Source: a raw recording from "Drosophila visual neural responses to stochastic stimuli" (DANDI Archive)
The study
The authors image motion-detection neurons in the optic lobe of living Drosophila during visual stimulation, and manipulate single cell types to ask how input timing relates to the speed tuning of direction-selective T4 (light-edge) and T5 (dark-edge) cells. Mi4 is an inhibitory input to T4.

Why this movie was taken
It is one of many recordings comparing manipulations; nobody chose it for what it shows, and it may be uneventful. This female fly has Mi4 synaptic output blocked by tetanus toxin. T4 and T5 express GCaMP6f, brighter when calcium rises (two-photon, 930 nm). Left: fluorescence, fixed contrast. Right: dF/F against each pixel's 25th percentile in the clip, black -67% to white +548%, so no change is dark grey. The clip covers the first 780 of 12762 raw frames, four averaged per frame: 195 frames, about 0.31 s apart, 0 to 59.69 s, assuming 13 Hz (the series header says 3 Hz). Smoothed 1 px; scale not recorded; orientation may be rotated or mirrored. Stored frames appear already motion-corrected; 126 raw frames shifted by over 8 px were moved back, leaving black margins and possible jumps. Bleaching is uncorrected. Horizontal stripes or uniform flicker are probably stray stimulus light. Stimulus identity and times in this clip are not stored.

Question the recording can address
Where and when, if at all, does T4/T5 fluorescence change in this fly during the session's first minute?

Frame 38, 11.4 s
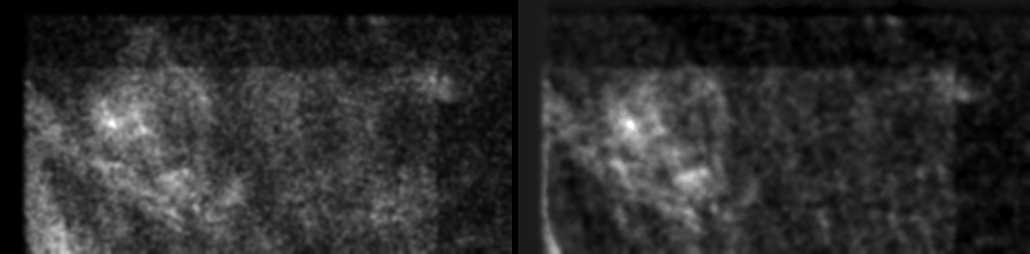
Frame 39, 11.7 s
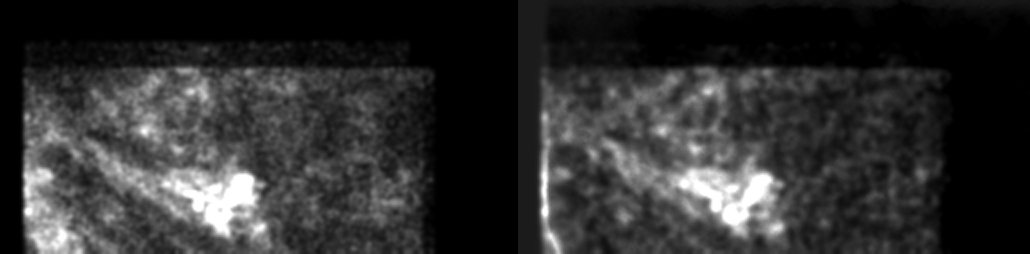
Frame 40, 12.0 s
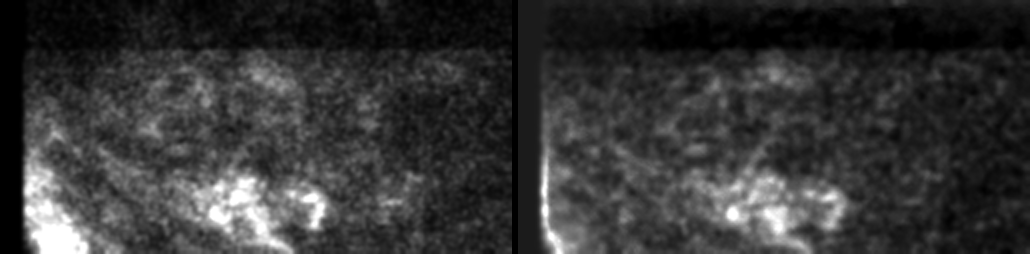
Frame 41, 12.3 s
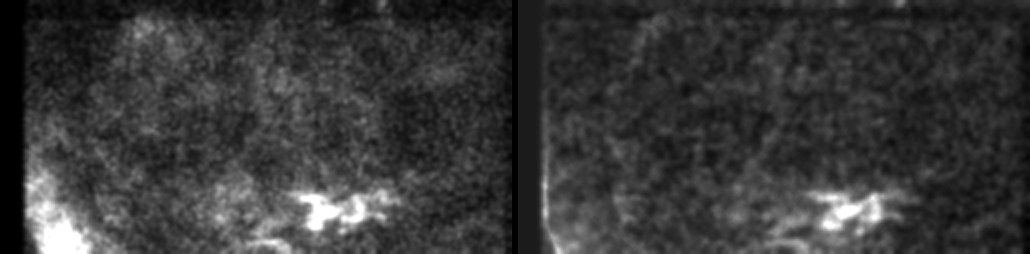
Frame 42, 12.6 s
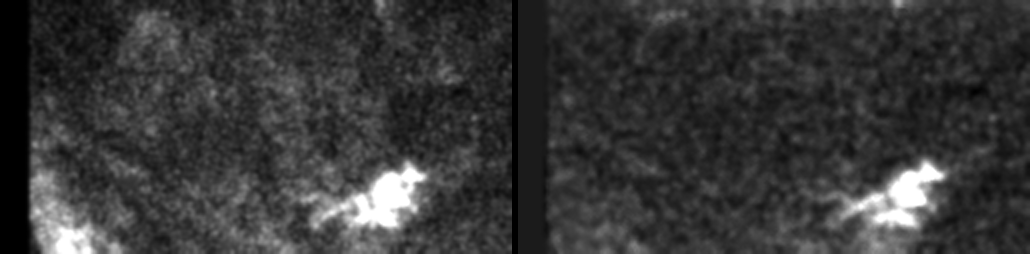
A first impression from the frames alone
Outward and inward responses seem to run in two side-by-side lanes, not back along one path. Seen: at matching distances from the bundle, the outward groups (12.3-13.5 s, 24.6-25.5 s) lie nearer the indicator-rich corner side of the field. The inward groups (33.8-34.2 s, 45.8-47.4 s) lie farther from it, offset by roughly a sixth of the field height by eye. The frames at 45.8 and 47.4 s show the offset with tissue near its usual place. The lanes come close together near the bundle. Known: T4/T5 subtypes with opposite preferred directions send terminals to different lobula plate layers. Inference: the reversal may recruit different subtypes in adjacent layers, rather than the same cells in reverse order. That would mean direction selectivity can be read here despite lost Mi4 release. The summary speaks only of overlapping tissue. Displacement at 33.8-34.2 s weakens that part of the comparison.

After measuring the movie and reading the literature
Opposite motion directions light up separate neighbouring bands
In this fly's motion-sensing brain area, two waves of activity sweeping one way and two sweeping the other way run in separate neighbouring bands, as expected if cells preferring opposite directions end in different layers; the same pairing appeared in all six flies examined, including three with one inhibitory input genetically blocked.

T4 and T5 cells come in four subtypes, each preferring one cardinal direction and sending its axon to one of four lobula plate layers, T4 and T5 of like preference together. A light and a dark edge moving the same way should therefore sweep the same band, and edges moving back should sweep a neighbouring one.

What could not be tested comes first. There is no stimulus log, no layer marker, no unmanipulated control and no check of the toxin. A spatial-shift null in the main movie was inconclusive (9% of shifts matched the observed agreement). The case rests on held-out episodes and on repetition across flies.

In this recording, after re-registration on resting fluorescence, outward sweeps at 12-14 s and 24-25.5 s occupy one oblique band and inward sweeps at 33.5-34.5 s and 46-47.7 s another, mostly 20-35 native pixels apart in a field 127 high. Same-direction masks share 76% and 56% of the smaller mask; opposite ones 0-11% in the right part of the field. Lanes defined from one outward and one inward episode predict the held-out pair: 0.44-0.95 dF/F in the matching lane, at most 0.09 in the other. Over the whole field separation is looser: episode 1 also responds weakly in the wrong lane. The claim that lanes meet near the bundle is weak.

The same held-out test gave the expected order in all six flies (24 of 24 comparisons; 20 of 20 without rec_15982261, whose fourth episode is near noise), with one slight margin in rec_15982577. That fly also goes against the map-correlation test for the second direction, which holds in five of six.

In-plane motion does not explain the bands: superimposing them takes 22-26 px, and separate tissue blocks register within about a pixel. Resting anatomy in opposite episodes matches nearly as well as in same-direction ones (0.89-0.93 against 0.92-0.96), which makes a focus change unlikely here, though less so in rec_15982793. Frame averaging and smoothing are too small to create the offset.

Background light, clearest in rec_15982577, rises with the first and third episodes and falls after the second and fourth, suggesting light then dark edges each way. This is an inference.

The reader's interpretation, different subtypes in adjacent layers, is well supported as to direction; the identity of the layers is inferred. Three of three Mi4-blocked flies keep the sorting, but how normal it is cannot be judged. The nearest paper opened, PMC5047565, already shows direction-specific sublayers, and a review reports that blocking Mi4 spares directional behaviour. The source paper could not be opened. This is textbook layer mapping, seen clearly.

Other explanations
1. Residual in-plane motion doubles one path: <2%. Superimposing opposite masks takes 22-26 px, against uncorrected differences of at most about 13 px that were then corrected; the pattern recurs in flies with shifts of 1-3 px. 
2. Focal-plane change exposes different neurites: about 3%. Resting anatomy outside responding pixels correlates 0.89-0.93 between opposite episodes and 0.92-0.96 between same-direction ones, quiet early-late 0.94; five other flies repeat the pairing. Against me: in rec_15982793 opposite-episode anatomy is only 0.71-0.86 (same-direction 0.86-0.89), so focus could contribute there, and brief axial movement in the main fly is likely. 
3. Lanes sorted by light versus dark (T4 vs T5): <2%. Light and dark of one direction share 0.76/0.56; opposite light sweeps share 0.02 on the right side. 
4. Same cells in reverse order with adaptation: about 2%. Held-out lanes stay near zero in the opposite episode. 
5. Direction-sorted bands outside the lobula plate: about 5%. Not excluded by any marker; subtype dendrites are intermingled in medulla and lobula (established knowledge), so bands are not expected there. 
6. Processing: the 4-frame average smears 0.31 s along the travel axis and 1 px smoothing blurs 1 px; neither makes bands 20 px apart. The 25th-percentile dF/F panel was not used for the lanes. Pasted-back frames distort frames 38-40, which were left out of the lane masks.

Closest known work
Nearest: PMC5047565 (opened, passages read): T4/T5 terminals imaged in vivo; the four cardinal directions activate specific lobula plate sublayers. Same: direction-segregated bands. Differs: gratings, GCaMP5, no Mi4 block. 
PMC5582866 (opened): layers 1-4 = front-to-back, back-to-front, up, down, T4 and T5 of equal preference in one layer; predicts light and dark edges sharing a lane. Differs: apparent motion, no Mi4 block. 
PMC7069908 (opened, review): layers as above; says blocking Mi4 had no effect on directional behaviour (Strother et al. 2017, not opened). Differs: behaviour, not T4 imaging. 
PMC13211874 (opened): T4/T5 direction selectivity by layer after C2/C3 block; different input cells. 
Maisak et al. 2013, the primary layer map, known only from citations; not opened. PMC3830704 not available. 
Left as new: at most, that single-trial band separation is visible in three Mi4-TNT flies.

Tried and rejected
Rigid re-registration did not remove the offset. Translation of masks helps only at 22-26 px. Spatial-shift null inconclusive (9% of shifts >= observed); the per-pixel light/dark index correlations of a check are therefore not used as significance tests. Whole-field overlap of opposite light episodes is 0.26-0.49 across flies: opposite bands are not fully exclusive, and in rec_15982261 the overlap of episodes 2 and 3 is 0.52. In rec_15982577 same-direction overlap for the second pair (0.29) barely exceeds opposite overlaps (0.26, 0.22), so calling that fly clean for both polarities, as my first version did, was wrong. Held-out lane test and anatomy (focus) test added in a check. Convergence near the bundle: too few pixels.

